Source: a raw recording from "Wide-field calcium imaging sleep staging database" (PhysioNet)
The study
A collection of live widefield GCaMP recordings from 12 mice at 16.81 Hz, divided into 10 s epochs that the authors scored as wake, NREM sleep, REM sleep or artefact. The exact mouse line is not stated.

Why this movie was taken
It is one recording of many, from mouse Ms3. This minute was picked to hold a change of state if there was one, not for what the images show, so it may be uneventful. The authors scored 0 to 30 s as REM sleep and 30 to 60 s as awake; no stimulus is mentioned. The single view shows the whole dorsal cortex, front apparently up, with black outside the brain. Grey level reports GCaMP signal: mid-grey is baseline, white +2.2%, black -2.2%, one contrast throughout. There are 504 frames over 60 s (about 0.12 s apart), each the mean of 2, enlarged 4-fold; the file check counts only about 252 distinct frames, so some may repeat. Scale not recorded. Single cells are not resolved. The whole-brain mean appears to have been removed, so shared slow waves are hidden and regions can look opposed.

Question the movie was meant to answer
How is calcium signal distributed across the dorsal cortex over this minute, and does its pattern differ between the scored states?

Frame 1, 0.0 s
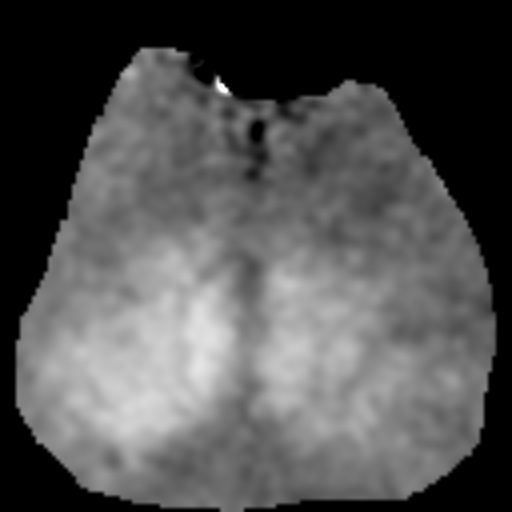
The dorsal cortex of a sleeping mouse is reporting its own population activity: when neurons fire, calcium enters and GCaMP brightens, so each patch pools many cell bodies, dendrites and axons. Motor areas lie in front, somatosensory areas laterally, and retrosplenial, parietal and visual areas behind. Thalamic and corticocortical loops, with callosal links between hemispheres, usually make matching areas fluctuate together, while brainstem and basal forebrain neuromodulators set the state. In REM sleep, known from other work, acetylcholine is high and noradrenaline and serotonin nearly silent, so cortex is activated internally without the slow alternation of NREM. The recording asks whether this spatial pattern changes when the mouse wakes.

The authors score this moment as REM, and activity is biased toward the back of the cortex. Medial posterior cortex, probably retrosplenial, and the neighbouring parietal and visual areas are above baseline on both sides, more strongly in the hemisphere at left, whereas frontal motor territory sits near or slightly below it. Other mouse studies report strong retrosplenial and posterior activity in REM, which fits, but one frame cannot establish a state signature. Because the whole-brain mean was removed, the frontal dip may be only relative. The dark midline strip probably marks the sagittal sinus, not silent neurons.

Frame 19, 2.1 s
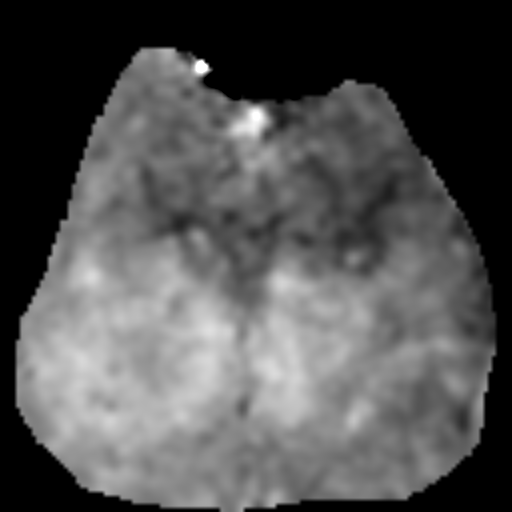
The cortex keeps its posterior bias, and the contrast between back and front sharpens. Retrosplenial, parietal and visual territory stays above baseline on both sides for the full two seconds, strongest medially around 0.7 s and then flatter and broader, especially in the hemisphere at left. Frontal motor territory falls further below baseline from about 0.7 s onward, on both sides but deeper at right. A sustained posterior drive, probably carried by cholinergic activation and retrosplenial-parietal-visual loops, fits REM: in other mice retrosplenial and visual activity dominates this state while motor cortex is suppressed (PMC9653484). No front sweeps across the cortex, but mean removal would hide a slow wave shared by all regions, so this does not by itself exclude NREM-like activity. The frontal fall could be real quieting of motor networks, or the relative dip expected after mean removal.

The fine dark lines and small ring-like spots along the motor-sensory border resemble surface vessels, so blood volume or slight brain movement may contribute. The front midline flips from dark to bright and flickers, more likely sinus or edge signal than neuronal firing.

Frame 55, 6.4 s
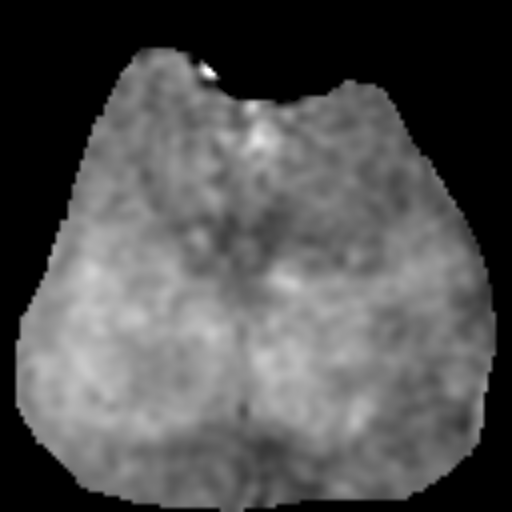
The cortex holds its REM pattern for most of this interval, then the front-to-back contrast eases. Retrosplenial, parietal and visual areas stay above baseline and motor areas below it through 5.7 s, so posterior networks are probably under sustained drive rather than taking part in a brief burst. By 6.4 s the motor dip has shallowed by similar amounts on both sides, leaving the right still deeper, and the medial posterior signal is weaker. Lateral, probably somatosensory, cortex is relatively brighter: it has climbed slowly at left throughout, and rises to near baseline at right. Activity may be shifting among networks within REM, but with the mean removed, a fall in one region can make others appear to rise.

The hindmost midline strip darkens gradually from about 3.6 s and is darkest at 6.4 s. It lies near the large venous sinuses and perhaps the colliculi. Blood volume rises strongly in REM in other mouse studies (PMC7758068), so haemoglobin absorption could explain this slow fall at least as well as neuronal quieting.

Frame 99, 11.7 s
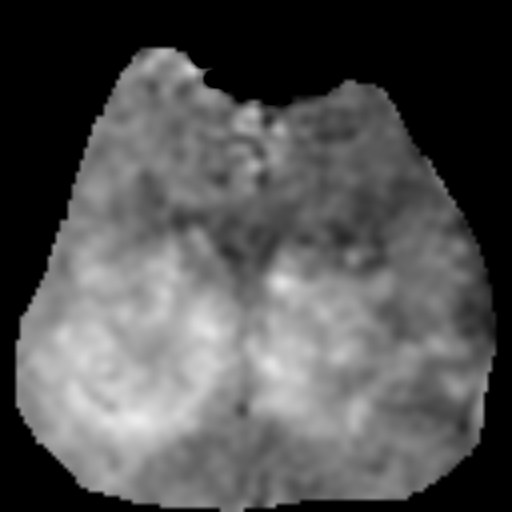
The cortex has not settled into a new pattern; after easing further it swings back to the posterior-dominant REM state, nearly as strongly as in the opening seconds. Retrosplenial and posterolateral activity is weakest at about 8 to 9 s, recovers from 9.5 s, and is bright on both sides by 11.7 s, while medial motor cortex remains low. In the hemisphere at left, a medial retrosplenial band and a posterolateral arc, probably higher visual areas, outshine the territory between them, probably primary visual cortex. Association networks may therefore be recruited more than primary visual cortex, as internally driven activity without visual input could produce.

The dip along the motor-sensory border deepens to about 9.9 s, as the front midline signal peaks, then eases within about a second. Because that signal hugs the sinus and the unstable front edge, blood or slight movement, perhaps a REM twitch, is likelier than a frontal burst. The hindmost midline strip lightens and darkens again rather than falling steadily, which weakens my earlier suggestion of a slow blood-volume rise there.

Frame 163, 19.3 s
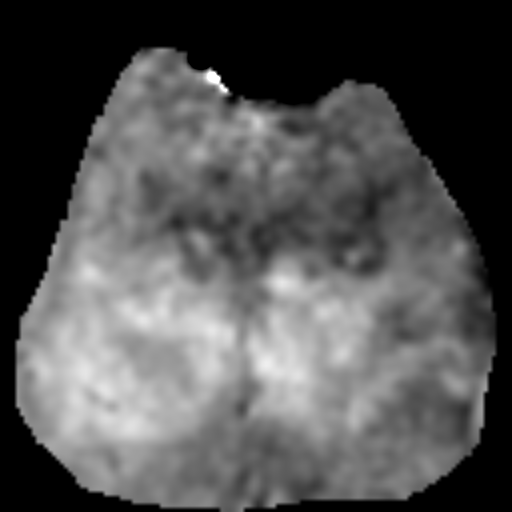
The cortex remains in the same posterior-dominant REM pattern, but its strength rises and falls over seconds. Retrosplenial, parietal and visual areas weaken from about 14.2 to 16.8 s, mainly in the hemisphere at left, then recover by 19.3 s. With the easing between about 6 and 9 s, this suggests slow waxing and waning of excitability, perhaps through fluctuating cholinergic or thalamic drive, though slow blood-volume changes could contribute. Frontal motor cortex at left rises to about 0.3% above baseline as the posterior signal is weakest, although medial motor cortex stays low, so the motor areas do not behave as one block.

In the hemisphere at left, the probable primary visual area drops nearest to baseline at 15.5 to 16.8 s, but in parallel with its surround, keeping an offset of roughly 0.4%. The posterolateral cortex at right stays low with no matching dip at left, so this pattern is not fully bilateral.

The front midline spot peaks near 15.5 s and fades, yet the medial motor dip is deep again at 19.3 s. That weakens the link I drew between them: real motor quieting or mean removal may sustain the dip, while the spot remains probably vascular or movement-related.

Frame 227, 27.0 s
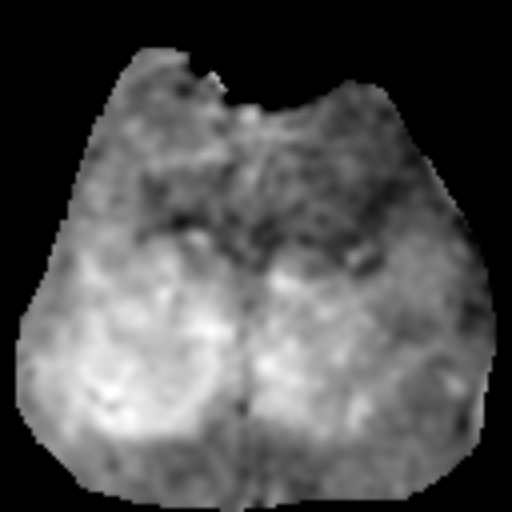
The posterior cortex goes through another weak-to-strong cycle, still within scored REM. Retrosplenial, parietal and visual areas sag from 20.6 to 23.1 s, begin recovering by 24.5 s, then jump by about half a percent between 26.2 and 26.8 s and are strongest so far at 27.0 s, on both sides but mainly in the hemisphere at left. Repeated swings over seconds fit slowly varying cholinergic or thalamic drive; the quick last step resembles the transient retrosplenial and visual activation described in phasic REM in other mice (PMC9653484), though no eye or facial movement is recorded here.

In the hemisphere at left, the probable primary visual area is lowest around 21.8 s, then rises by about as much as its surround and remains roughly 0.5% below it. It therefore follows the same drive with an offset, so preferential recruitment of association areas is not confined to weak phases.

Medial motor cortex is low again at 27.0 s, and the hindmost midline strip darkens, partly perhaps as the counterpart of the posterior rise after mean removal. The front midline spot flips from bright at 23.1 s to dark at 25.6 s, again suggesting blood or movement. No wake-like reorganisation is evident yet.

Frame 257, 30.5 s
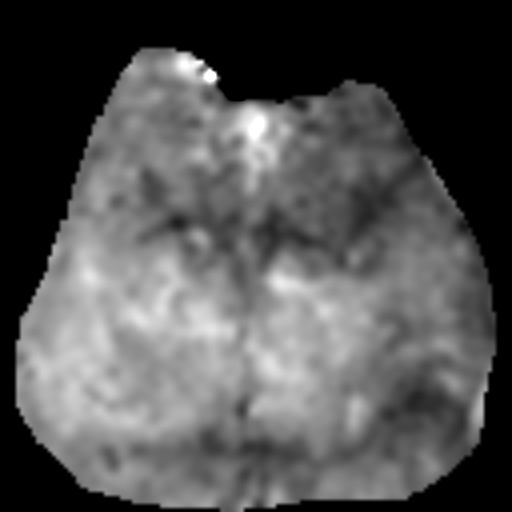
The posterior cortex holds its strong REM drive until 29.3 s, then loses much of it within about 0.6 s, right around the scored REM-to-wake boundary. Retrosplenial and visual areas dim, most clearly in the hemisphere at left, where the retrosplenial arc fades and probable primary visual cortex falls closest to baseline. Parietal patches near the midline persist at 30.5 s. The hindmost midline strip lightens as the posterior signal falls, consistent with a mean-removal counterpart.

Arousal could do this: in other work, noradrenergic and serotonergic neurons resume firing at waking and reshape cortical excitability. This drop looks more abrupt than the earlier sags, fast enough for a real fall in firing followed by GCaMP decay. But REM sags reached similar levels, and scoring in 10 s epochs cannot time waking exactly, so one drop does not prove a switch.

Motor cortex stays low along its posterior border, so no clear motor activation accompanies it. The brightening front midline and left front edge could reflect movement on waking.

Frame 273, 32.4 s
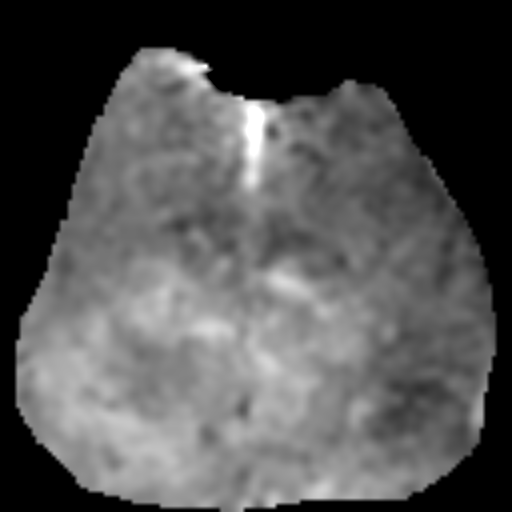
The cortex is moving away from its late-REM pattern in steps, with different regions changing at different times. The posterior pattern sags to its weakest around 30.8 s, then rebounds by 31.5 s. As it does, within about 0.4 s from 31.2 s, the dark hindmost strip lifts to or above baseline on both sides, most strongly at left. Posterolateral cortex at right falls to about 1.2% below baseline, among its deepest dips of the minute so far, and lateral, probably somatosensory, cortex sinks at right by 31.5 s and at left by 32.4 s, when the dip along the motor-sensory border also starts to shallow. Waking neuromodulators could be redistributing activity this way, but no motor or somatosensory activation appears.

In the hemisphere at left, probable primary visual cortex lies near baseline inside a brighter medial and posterolateral surround, as in the weak REM phases, so this feature does not mark waking.

The hindmost strip rises while the retrosplenial signal is also rising, which weakens my mean-removal explanation for it; the falls at right could be the counterpart instead. The front midline streak lengthens along the sinus and the rear edge sharpens in the same step, making movement or blood-volume change on arousal plausible.

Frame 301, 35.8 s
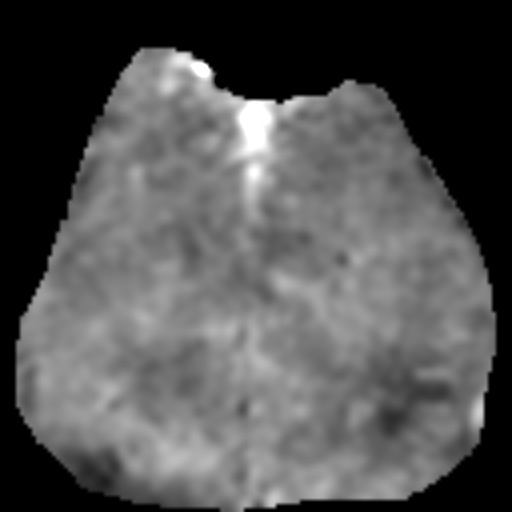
The cortex loses much of its posterior-dominant pattern over these three seconds, as it could if arousal weakens the internal drive of REM. Retrosplenial and parietal areas fade gradually, motor cortex eases toward baseline, and lateral somatosensory cortex recovers on both sides. The fade takes seconds, slower than GCaMP needs to decay, and the fine vessel-like detail fades with it. In other mice, blood volume raised in REM reverses within seconds of waking (PMC7758068), so haemoglobin may share in this slow decline.

The fade is interrupted from about 34.8 to 35.5 s: medial motor cortex deepens again, the posterolateral patch at right sinks to about 1.2% below baseline, the vessel-like lines sharpen and the front midline flares. All of this releases by 35.8 s, when the front-to-back contrast is very shallow. Probable primary visual cortex at left stays below its surround.

The hindmost cortex at left brightens from 33.9 s beside an already dark corner. By 35.2 s it saturates and the corner is bright too, and by 35.8 s the corner is dark again. This one-sided, edge-hugging reversal in step with the midline flare suggests movement, perhaps of the waking mouse, although a local visual burst could contribute to the initial rise.

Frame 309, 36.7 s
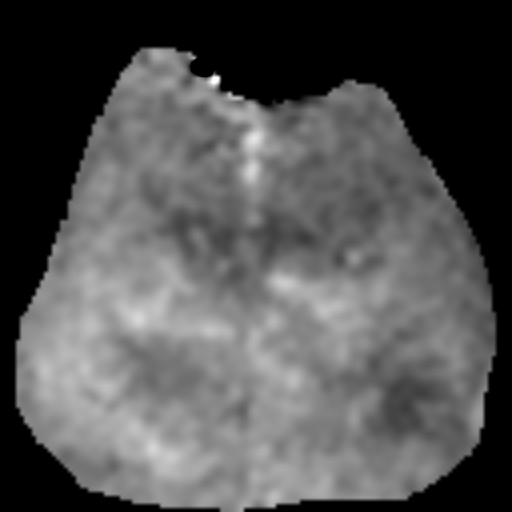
The cortex rebuilds its front-to-back contrast within about half a second, so the flattening at 35.8 s was only momentary and not a lasting wake pattern. Medial motor cortex dips first beside the midline at right by 35.9 s, then on both sides by 36.3 to 36.6 s, while bands just behind it, probably parietal and medial (trunk or hindlimb) somatosensory cortex, brighten in both hemispheres. Posterolateral cortex at left rises last, by 36.6 s. Local excitation of parietal-somatosensory networks, perhaps by body feedback if the mouse is moving, could produce this, but the paired motor dip may be partly mean removal.

Probable primary visual cortex at left and the posterolateral patch at right remain low, so these features persist across the scored states. The hindmost dark rim at left shrinks by about 36.3 s as the front midline streak dims, suggesting that a shared movement or blood-volume disturbance is settling, although the streak partly returns at 36.7 s.

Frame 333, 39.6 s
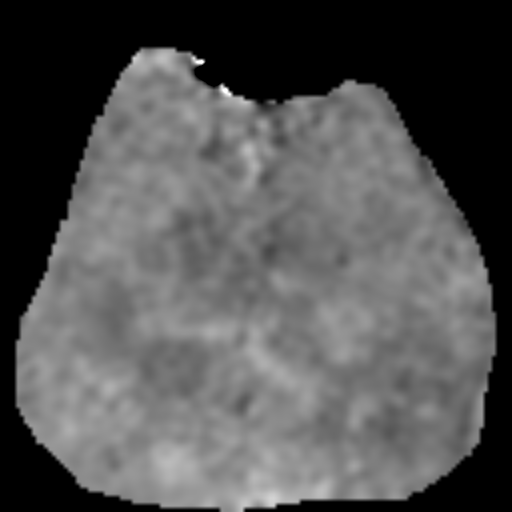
The cortex gives up most of its regional contrast and evens out. Until about 37.2 s medial motor cortex and the posterolateral patch at right stay deep, while parietal and medial somatosensory bands are bright. The parietal bands lose more than half of their signal by 37.7 s, fast enough for a fall in firing followed by GCaMP decay, and the rest weakens gradually until 39.6 s. The fine vessel-like detail weakens over the same seconds, so blood volume settling after sleep may share in the slower part. The even state outlasts the flattening at 35.8 s and fits waking, in which neuromodulators favour desynchronised activity in other work. Activity shared by all regions would be hidden, however, so flat does not mean quiet.

Faint bands remain around probable primary visual cortex at left, still slightly low, and lateral somatosensory cortex at left dips late. The posterolateral patch at right recovers to within about 0.3% of baseline, so I was wrong to call it persistent.

A bright-dark pair at the right motor-sensory border, probably a vessel, loses its bright half during the fast drop. The front midline streak is brightest near 37.3 s, stays bright until about 38.2 s and then fades, only loosely following the cortical pattern.

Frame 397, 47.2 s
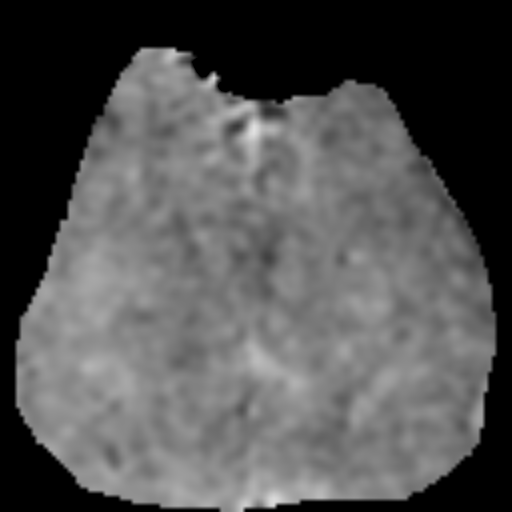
The cortex stays in the low-contrast pattern through these seven seconds, now tilted modestly toward lateral, probably somatosensory, cortex instead of the retrosplenial and visual areas favoured in REM. This lateral territory brightens on both sides by about 41 s. The right side is highest near 41 to 42.5 s and fades by 46 s, whereas the left grows to about 0.5% near 45.5 s and is still raised at 47.2 s, so the two sides follow different courses. Whisker, face or limb feedback through thalamus could drive it in an awake mouse, but no behaviour is shown. Probable primary visual cortex at left and posterolateral cortex at right dip near 44.7 s, perhaps exaggerated by mean removal.

Posterolateral and hindmost cortex at left brighten briefly around 43.6 s, with a shallow frontal dip at right, and a frontal dip recurs near 45.7 s. Motor cortex otherwise lies near baseline, so no broad motor activation appears. The late lateral dip at left, noted at 39.6 s, was therefore transient.

A thin oblique streak beside the posterior midline keeps its shape throughout, suggesting a vessel contribution rather than only retrosplenial firing. The front midline spot still flips, from very dark at 40.9 s to bright later, as blood or movement could produce.

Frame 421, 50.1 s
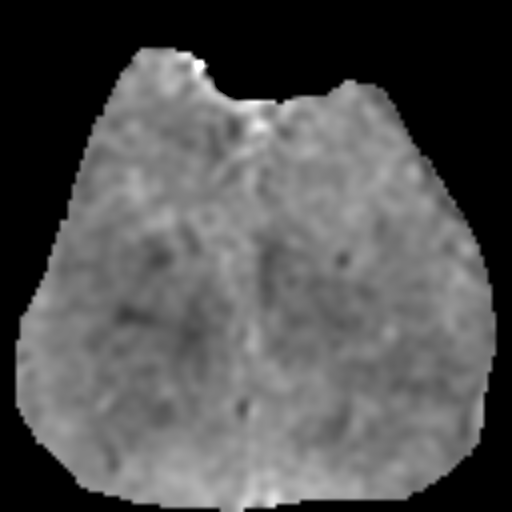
The cortex, still within scored wake, shifts its relative activity away from the middle: medial somatosensory and parietal territory sinks below baseline while parts of motor cortex rise slightly above it. The dip is already present on both sides by 48.6 s, broader at left and hugging the midline at right, and deepens to about 0.4% in each by 50.1 s. Medial motor cortex is then raised by only 0.1 to 0.2%, and frontal motor cortex at right but not at left. This roughly reverses the REM contrast, far more weakly, and ends the lateral tilt seen earlier in wake. Motor networks may be engaging as somatosensory-parietal firing falls, but mean removal could make either change produce part of the other.

A thin, vessel-like line darkens within the left dip as it deepens over about two seconds, so rising blood volume absorbing light could explain part of it. The hindmost cortex brightens at left by 49.1 s and is raised there and along the midline, with little change at right, possibly visual activity, although the rear edge has been unstable. The oblique streak beside the posterior midline largely fades, so its earlier persistence was weaker evidence for a vessel than I suggested.

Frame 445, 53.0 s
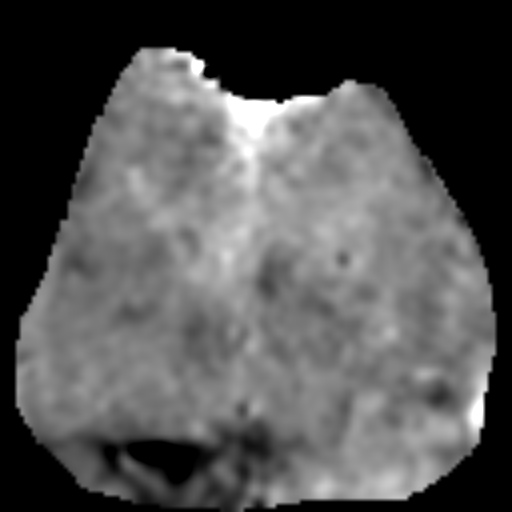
The cortex first evens out again, so the central dip with raised motor areas was another passing wake pattern. Somatosensory and parietal territory recovers on both sides from 50.7 to 51.8 s, leaving a shallow dip over medial retrosplenial and probable primary visual cortex at left, while motor cortex stays near baseline. The thin dark line at left nearly vanishes by 52.0 s and returns by 52.5 s, too quick for the slow blood-volume rise I proposed, so slight movement is likelier.

Between 52.5 and 53.0 s the hindmost cortex at left, brightest around 51.5 to 52.0 s, drops past the dark limit, while the front midline and right rear edge turn bright and a bright-dark pair appears in posterolateral cortex at right. Sharp, opposed changes at several edges fit tissue or vessels shifting as the awake mouse probably moves, not sudden visual silencing. This repeats the edge-hugging reversal near 35 s, weakening my suggestion of visual activity there. Medial motor cortex rises by up to about 0.5% on both sides and lateral somatosensory cortex at left dips, but beside the flaring front midline and within the same half second this cannot be separated from movement. Parietal areas change little.

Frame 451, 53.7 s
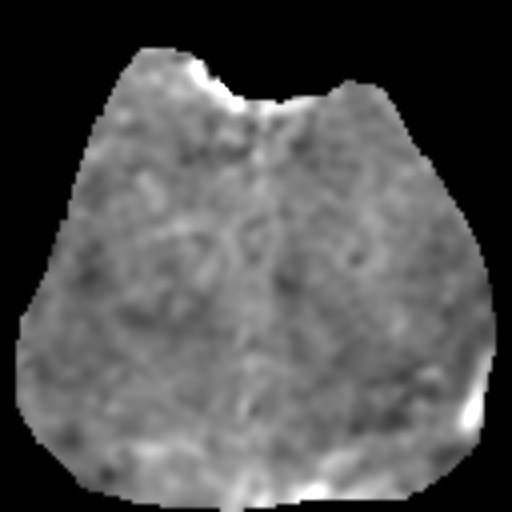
The disturbance at the cortical margins lasts about half a second more and then partly resets, probably as the awake mouse moves and settles, but the cortex between is not unaffected. Medial motor cortex stays 0.3 to 0.5% above baseline on both sides until 53.6 s and begins to fall by 53.7 s, while lateral, probably somatosensory, cortex at left sinks to about 0.6% below and is slow to recover. Real motor activation accompanying movement would fit, as would tissue shift, and mean removal could link the two.

The hindmost cortex at left fluctuates but keeps a core past the dark limit until 53.6 s, then flips above baseline by 53.7 s in a single step. GCaMP can rise that fast, but the front midline brightness shrinks in the same step, and paired bright-dark spots have sharpened along the midline vessels since 53.4 s, so returning tissue position is likelier than sudden visual firing.

Not everything resets: the lateral rear edge at right stays bright, and posterolateral cortex beside it stays dim, so some displacement or local change persists.

Probable primary visual cortex at left is faintly brighter than its surround at 53.3 to 53.6 s, opposite to the weak REM phases, but this fades by 53.7 s and is too small to call activation.

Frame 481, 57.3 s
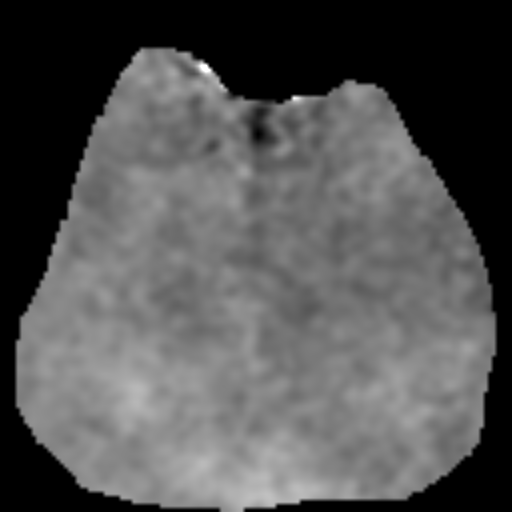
The cortex re-enters a stronger form of the wake pattern seen at 50.1 s: parietal and medial somatosensory territory sinks while motor areas behind the frontal edge rise. The dip is present on both sides by 55.4 s. It reaches about 0.5% below baseline near 56.1 s at left and 0.6% near 56.8 s at right, and early on includes retrosplenial and probable primary visual cortex. Its two halves broadly match and spare the midline strip, as expected of callosally linked areas quieting together, perhaps while motor networks engage. Mean removal could still exaggerate the opposition, and blood volume could deepen the dip.

The hindmost cortex at left climbs above 1% within a few tenths of a second of the edge disturbance, from about 53.9 s, and fades from 55.4 s while a midline rise persists. The neighbouring primary visual cortex dips meanwhile, and the strip lies at the margin near the sinuses, so displacement or blood remain likelier than visual firing, although the broad shape leaves a neuronal part possible.

By 57.3 s the whole pattern has collapsed, leaving only a slight posterior lift. GCaMP can decay that fast, but the front midline flips from bright to dark over the same step, so movement may contribute.

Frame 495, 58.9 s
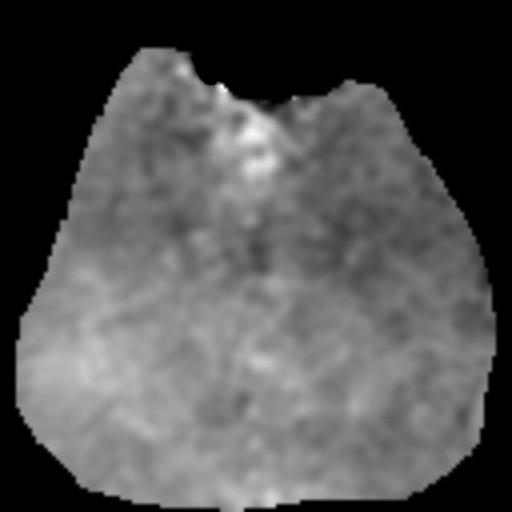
The cortex swings from the raised motor areas of 56.7 s, through a near-even moment until 57.5 s, to the opposite balance: motor territory falls to about 0.5% below baseline on both sides by 57.9 s and stays low, less deeply, through 58.9 s, while cortex behind it is raised. The posterior rise is sharpest at 57.9 to 58.0 s, when posterolateral cortex at left reaches about 0.8% and probable primary visual, retrosplenial and lateral somatosensory cortex lift with it, then it flickers at a lower level. Motor firing may be falling as sensory and posterior networks engage, though mean removal could make either change look like both.

This front-to-back contrast recalls REM at well under half its usual size, so that contrast alone does not separate the scored states. Its posterior part differs, however: it is led by posterolateral and lateral cortex at left, with retrosplenial cortex raised only modestly. Hindmost midline cortex stays raised by about 0.5%.

Sharp vessel-like lines appear along the motor-sensory border at 58.1 s and are largely gone by 58.3 s, and the front midline brightens strongly by 58.7 s, so movement probably contributes. The broad motor dip outlasts those lines, which makes movement alone a weaker explanation for it.

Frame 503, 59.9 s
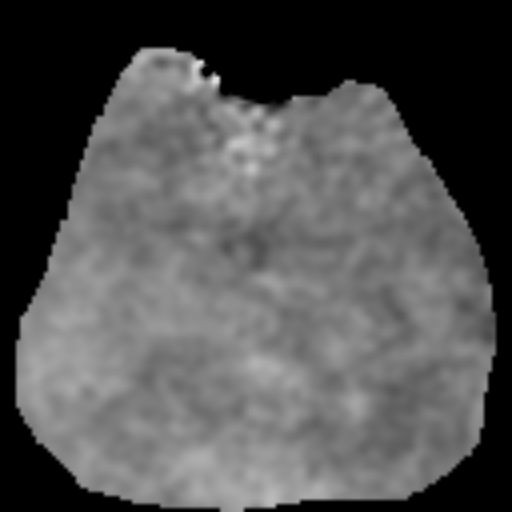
The cortex lets most of the motor dip go within about a second and ends the minute close to even, so the REM-like front-to-back contrast at 58.9 s was another brief wake pattern. Posterolateral and lateral somatosensory cortex at left drop first, by 59.2 s, and flicker down to near baseline. Frontal motor cortex at right recovers by about 59.5 s, whereas medial motor cortex stays low until about 59.7 s and remains roughly 0.2% below baseline at the end. Motor firing is probably recovering as sensory drive wanes, though mean removal could link the two.

Hindmost midline cortex simply stays raised by about 0.5%, as probable primary visual cortex at left and later posterolateral cortex at right dip slightly. The front midline stays bright until 59.4 s, then breaks up and fades, again probably blood or movement.

Over the minute, scored REM kept a waxing and waning posterior bias, with a front-to-back difference averaging about 1.4%, whereas scored wake, after a ten-second decline, passed through weaker, shorter-lived patterns that averaged near zero. One transition in one mouse, without behaviour or the shared signal, cannot establish that as a state signature.

